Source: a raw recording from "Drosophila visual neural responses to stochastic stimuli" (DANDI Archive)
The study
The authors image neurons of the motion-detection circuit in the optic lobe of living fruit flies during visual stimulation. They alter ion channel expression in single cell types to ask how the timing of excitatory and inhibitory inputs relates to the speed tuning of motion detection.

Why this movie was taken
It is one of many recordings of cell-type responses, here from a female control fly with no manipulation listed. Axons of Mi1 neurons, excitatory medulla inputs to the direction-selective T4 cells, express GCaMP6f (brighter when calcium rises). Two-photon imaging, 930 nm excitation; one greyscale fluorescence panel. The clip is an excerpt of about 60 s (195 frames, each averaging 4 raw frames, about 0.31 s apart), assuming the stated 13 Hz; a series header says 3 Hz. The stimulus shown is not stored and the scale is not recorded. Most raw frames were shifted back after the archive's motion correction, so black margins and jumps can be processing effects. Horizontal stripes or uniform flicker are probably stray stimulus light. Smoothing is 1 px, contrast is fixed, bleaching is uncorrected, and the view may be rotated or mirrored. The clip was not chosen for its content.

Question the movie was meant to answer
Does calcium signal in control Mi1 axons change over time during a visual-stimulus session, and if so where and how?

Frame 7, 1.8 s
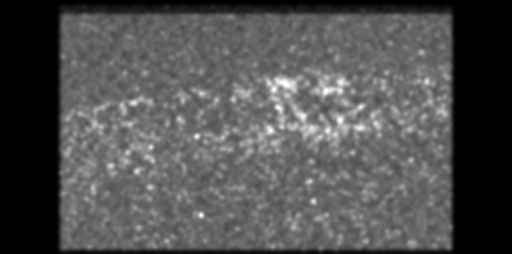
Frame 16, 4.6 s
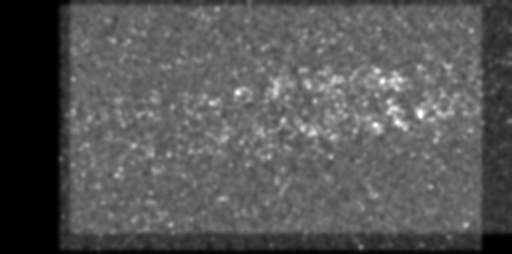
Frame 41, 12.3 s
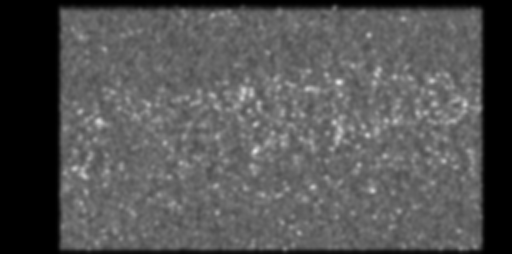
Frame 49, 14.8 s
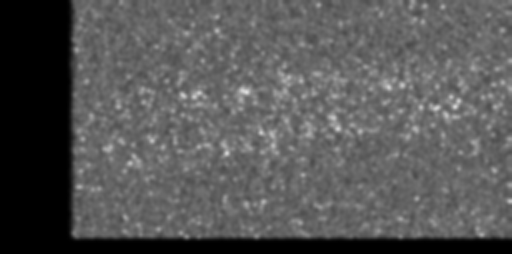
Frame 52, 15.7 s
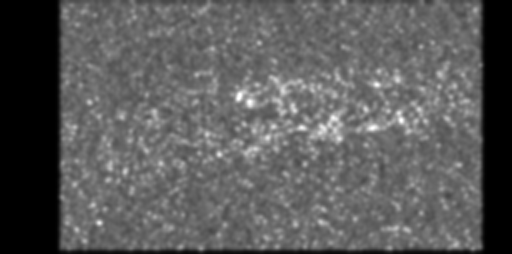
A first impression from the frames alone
A dip and late rebound recur at a similar phase in all six bright periods. The notes treated the dips one by one and blamed most on movement in depth. Lined up on a 10 s cycle starting near 2, 12, 22, 32, 42 and 52 s, they look ordered. Weak moments fall near 5.8, 14.5-15.4, 24.6-25.2, 35.1, 44.9 and 55.4 s, about 2.5-3.8 s into each cycle. Renewed signal falls near 6.5, 16.0-16.6, 25.5-26.2, 36.3-36.6, 45.5-46.8 and 56.0 s, about 3.4-4.6 s in. The rebound from 25.2 to 25.5 s occurs at unchanged alignment. Random motion should not repeat at one phase, so a repeated feature within the stimulus, an intrinsic transient-then-rebound in Mi1 or its inhibitory inputs, or stimulus-locked fly movement are candidates. The dataset concerns stochastic stimuli, so the input need not be a plain light step. The pattern was found after the fact in six cycles, with extra dips elsewhere (3.1, 22.8, 52.9 s).

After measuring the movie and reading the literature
One clip's dimming goes with brain movement
In one recording, fly visual nerve endings dim about three seconds into each of six bright periods and then re-brighten, the dimming falls when the brain sits at one end of its movement, and five other recordings do not show the full pattern.

What cannot be tested comes first: no stimulus log, behaviour record, depth reference or red marker is available, and the source paper could not be opened. Cause is therefore inferred.

Mi1 axons in this control fly brighten for about 5 s in every 10 s. The reader saw the signal fade about 3 s into each bright half and return. The fade is there in 6 of 6 cycles and both rows. A control that allows any dip phase reaches this contrast in 0.15% of trials, and off halves show no repeat. The return is less orderly: as a fixed-phase effect it rests on cycle 2.

The reader discounted movement because random motion should not repeat at one phase. The black margins, which record how far the raw field was displaced to align the layer, weaken that argument. All six dips include frames at the low-displacement position, which 36% of bright-half frames share; one random frame per cycle would do this with probability 0.0014 to 0.013. Signal follows displacement within its own cycle (rho 0.55, swapped 0.13, 0 of 265 swaps as high), and still does without the first two cycles (0.30, 0 of 9). But the coupling is clear in only three or four cycles and near absent in the last two. Displacement explains 28% of variance, about 60% of the dip survives regression, and the phase repeat of movement is itself marginal (p 0.065). Two rebounds occur without displacement. The 25.5 s rebound comes at steady alignment, one frame after a jump.

Optical or biological? Off-period brightness changes by only 1-3 grey levels with position, the axon pattern is alike in both positions, and calcium correlates more with earlier than later movement. These favour a real change, but the pattern test uses nine dim frames, GCaMP decay can skew the lag, and a focus change confined to responsive fibres would pass. I leave the two equal.

None of five other clips shows the full pattern, including the same fly's other recording, which has a late rise but neither dip nor coupling. An intrinsic Mi1 rebound is thus unlikely; the nearest opened paper describes a transient then a plateau for 5 s steps. A repeated stimulus feature or chance remains possible.

Processing: four-frame averaging blurs margins and movement within 0.31 s, and shifting back creates the black edges; an inner crop and a valid-pixel trace give the same result, so these are unlikely to have made the dips. A 60 s excerpt limits everything to six cycles. Movement confounds in two-photon imaging are known; only this instance is new.

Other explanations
1) Optical focus/depth change (0.25, part of the 0.50). For: large lateral movement; lower fibres dim with the layer (19.9 to 7.1). Against: off-period level hardly follows position (11.7 v 10.7 in 0-24 s; higher at high margin in 4 of 6 cycles but by 1-3 grey levels; rho 0.15-0.38 at lag 0 by margin measure); fine pattern alike in both positions (disattenuated r 0.97, but from 9 dim frames with split r 0.47, so imprecise). A focus change acting only on responsive fibres above a diffuse baseline would survive these tests.
2) Feature inside a repeated stimulus (0.28). For: look-elsewhere p 0.0015; residual after regression; late rise in the same fly's other clip. Against: cycle shapes differ, no dip in that clip, main and other5 cycles do not match consistently (r -0.6 to 0.7). Stimulus log absent, so untested.
3) Intrinsic Mi1 transient then rebound, or delayed inhibition (0.07). Against: 0 of 5 other clips; published 5 s light-step response is transient then plateau. Not excluded for other stimuli.
4) Chance after post hoc selection (0.15). p 0.0015 becomes about 0.01 over six clips, and only six cycles exist.
5) Margin, averaging or misregistration artefact (<0.05, counted within the others). Low- and high-margin averages align; a valid-pixel trace gives the same repeat (p 0.0065).

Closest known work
PMC13211874 (passages read), nearest for the response: Mi1>GCaMP6f with 5 s ON / 5 s OFF full-field flashes gives a transient then a sustained plateau. Same cell, indicator and epoch length; differs in that no dip at 3 s or rebound is described in the passages read, and the stimulus here is unknown.
PMC7318612 (passages read), nearest for the movement: z-motion changes two-photon synaptic signals and their apparent correlation with running, in mice.
PMC10256145 (passages read): Mi1 axons, 1 s steps; moving surround alters time-course; cells with movement-driven trial variance excluded.
PMC4443275 (passages read): walking, flight and octopamine raise responses of fly lobula plate cells, not Mi1.
PMC8891015 (passages read): Mi1 voltage receptive fields; no bearing on slow rebounds.
PMC12214772, PMC3411070 (search openings only): brain motion confounds in a moving animal; octopamine and contrast sensitivity.
Left as new: only this instance, one clip of one fly, of movement-linked Mi1 axon signal.

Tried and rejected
Background flicker: background varies by a few grey levels and does not fall with the dips as a cause would need. Saturation: 0.02% of pixels. Separate behaviour of the two rows: none. Shared frozen stimulus, main against other5: no consistent match. Mean-profile comparison across movies: correlations change sign within 0.6 s of onset shift, uninformative. Coupling driven only by the first two cycles: weaker without them (0.55 to 0.30) but still above all 9 swaps at lag 0; at lag 1 one of 9 swaps matched it. I first labelled this 'artefact'; at 0.25 for an optical cause that was too strong. Two late searches were refused.

